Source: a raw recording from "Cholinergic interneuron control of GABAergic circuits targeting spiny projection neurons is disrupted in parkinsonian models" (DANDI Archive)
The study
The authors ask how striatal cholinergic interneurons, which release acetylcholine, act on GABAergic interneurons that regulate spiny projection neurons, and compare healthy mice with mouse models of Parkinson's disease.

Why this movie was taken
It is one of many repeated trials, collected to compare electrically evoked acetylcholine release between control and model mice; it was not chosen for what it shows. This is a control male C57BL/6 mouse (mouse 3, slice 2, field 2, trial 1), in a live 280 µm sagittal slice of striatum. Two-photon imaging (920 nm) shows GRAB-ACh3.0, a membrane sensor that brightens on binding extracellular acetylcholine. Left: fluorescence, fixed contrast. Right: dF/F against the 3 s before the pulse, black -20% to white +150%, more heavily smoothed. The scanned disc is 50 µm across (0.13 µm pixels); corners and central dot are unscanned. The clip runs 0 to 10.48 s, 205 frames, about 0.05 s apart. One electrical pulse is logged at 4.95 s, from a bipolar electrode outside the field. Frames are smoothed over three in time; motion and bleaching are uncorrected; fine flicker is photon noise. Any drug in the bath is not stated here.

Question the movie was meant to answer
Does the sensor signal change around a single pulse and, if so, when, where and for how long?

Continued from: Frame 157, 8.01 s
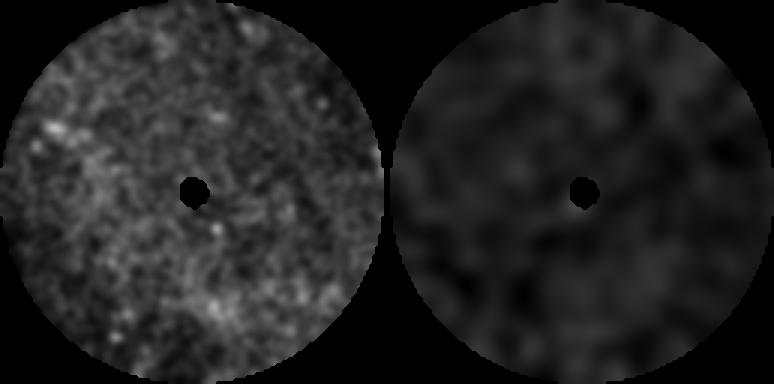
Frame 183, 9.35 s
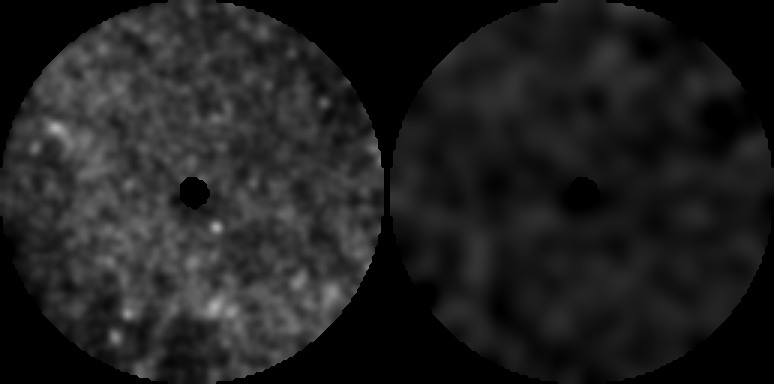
The striatal tissue still holds about its pre-pulse acetylcholine level from 3.1 to 4.4 s after the pulse, with neither delayed release nor a collective dip. GRAB-ACh3.0 dF/F averages about −1 to −3%, continuing the slow even slide expected of bleaching. The cholinergic axons have therefore given one brief, synchronous release in this trial, although out-of-step firing could continue within the steady background.

The raised patch beside the unscanned centre is gone at 8.22 s, returns weakly near 8.9 and 9.2 s, and gives way to a dark patch at 9.35 s. A varicosity releasing repeatedly could explain the rises, but the reversal at the scan edge favours noise. The dark spot near the right rim at 9.35 s is absent at 9.14 s, so it is not evidence of a cholinergic pause. The curved strand varies within photon noise and without a matching dF/F change.

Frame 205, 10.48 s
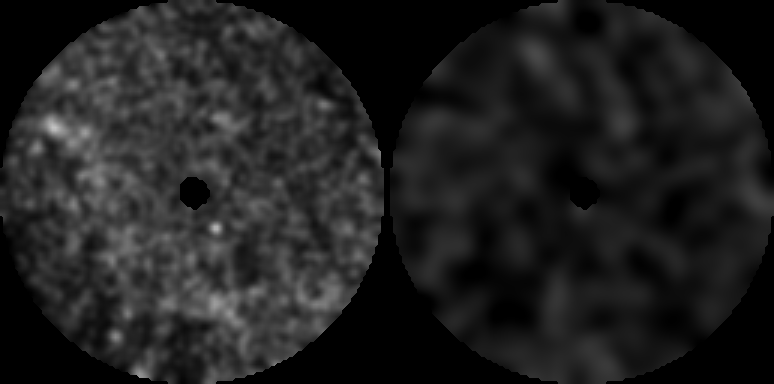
The striatal tissue ends the recording at about its pre-pulse acetylcholine level, 4.4 to 5.5 s after the pulse, with no late release and no collective dip. GRAB-ACh3.0 dF/F averages about −2 to −4%, on the same slow bleaching slope as before, and its weak patches change place between sampled moments. The mottling is stronger at 10.48 s, including two raised streaks above the centre that are absent at 10.27 s. Dark spots deepen alongside them, and the last frame has fewer neighbours for smoothing, so noise is likelier than release along axons.

Across this trial, the cholinergic axons released together around the pulse, sensor signal peaked within about 0.1 s, and about four fifths was gone by 0.5 s, with a small tail to about 1.5 s. Acetylcholinesterase probably contributed to that clearance, since inhibiting it prolongs the evoked signal of this sensor in other striatal slices [PMC13449880], although no blocker tests it here. This is one pulse, and it cannot exclude small asynchronous release or a shallow pause.

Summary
Cholinergic axons branch densely through striatal neuropil and release acetylcholine, which acetylcholinesterase and diffusion normally clear within a short time. GRAB-ACh3.0 reports acetylcholine reaching membranes, smoothed by the sensor's own binding and unbinding.

From 0 to 4.78 s the tissue showed no persistent release event, only a 2–3% early fall that fits bleaching, although steady, out-of-step release could hide in the baseline. At 4.88 s signal rose across the centre; temporal smoothing and scan order probably explain this apparent lead over the 4.95 s pulse. By 4.98 s nearly the whole field responded, at about 80% dF/F on average, without a wave from one source. This fits many varicosities releasing together.

The centre turned down at 5.03 s and the whole field by 5.09 s. At 5.14 s about 60% of the peak remained, by 5.19 s about half, and by 5.45 s about a fifth. The left half, which peaked no higher than the right, fell more slowly. A small tail, still 5% at 6.06 s, ended near 6.5 s. No second release or clear dip followed through 10.48 s, only a slow slide like bleaching. Hydrolysis, diffusion and sensor unbinding probably shaped the decline together.

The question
Yes: the sensor signal changes around the pulse, and this trial shows it clearly. The rise spans 4.88–4.98 s, covers nearly the whole disc and peaks around 4.98–5.03 s at just over 80% on average, strongest at the upper-left rim. It halves by about 5.19 s, is mostly gone by 5.45–5.65 s and reaches baseline near 6.5 s, about 1.5 s after the pulse. Pre-pulse frames to 4.78 s and late frames to 10.48 s supply the contrast.

The movie answers onset and mechanism only partly. Smoothing blurs timing below about 0.1 s, the sensor lags free acetylcholine, and one trial without blockers cannot establish how release was triggered, what cleared it, or any disease difference.

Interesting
1. Response size varied over micrometres. The upper-left rim led from 5.03 to 5.34 s, while pockets near the lower dark patch stayed weak, and the pattern at 4.98 s persisted in part at 5.14 s (correlation about 0.5). Release-site density could vary, but so could responsive membrane or background fluorescence. The pattern is fairly certain, its cause is not. Averaging repeated trials, saturating the sensor with agonist and labelling cholinergic varicosities would separate these.

2. Clearance was uneven in time and space. A main fall with a time constant of roughly 0.13–0.2 s gave way to a small tail from about 5.5 to 6.5 s, and the left half emptied more slowly than the right (single time constants of about 0.29 and 0.22 s). Another field of the same slice was back at baseline by about 6.0 s. The tail could reflect escaped transmitter, resumed firing or slow unbinding. Tissue movement is a poor explanation, because a shift of about 0.1 µm after the pulse largely outlasted the tail. I am moderately confident of the tail and the difference between the halves, less of any cause. Inhibiting acetylcholinesterase prolongs this sensor's evoked signal in other striatal slices [PMC13449880], so trial averages with a partial block and measured sensor off-kinetics would test it.

3. No clear collective dip followed the burst. Interneurons may not have paused, tonic acetylcholine may be too low for a pause to show, or the tail may have covered a pause of a few hundred milliseconds. My confidence is low, given bleaching and noise. Recording interneuron firing during imaging, with unstimulated bleaching controls and a muscarinic antagonist to reveal the sensor's acetylcholine-free level, would help.

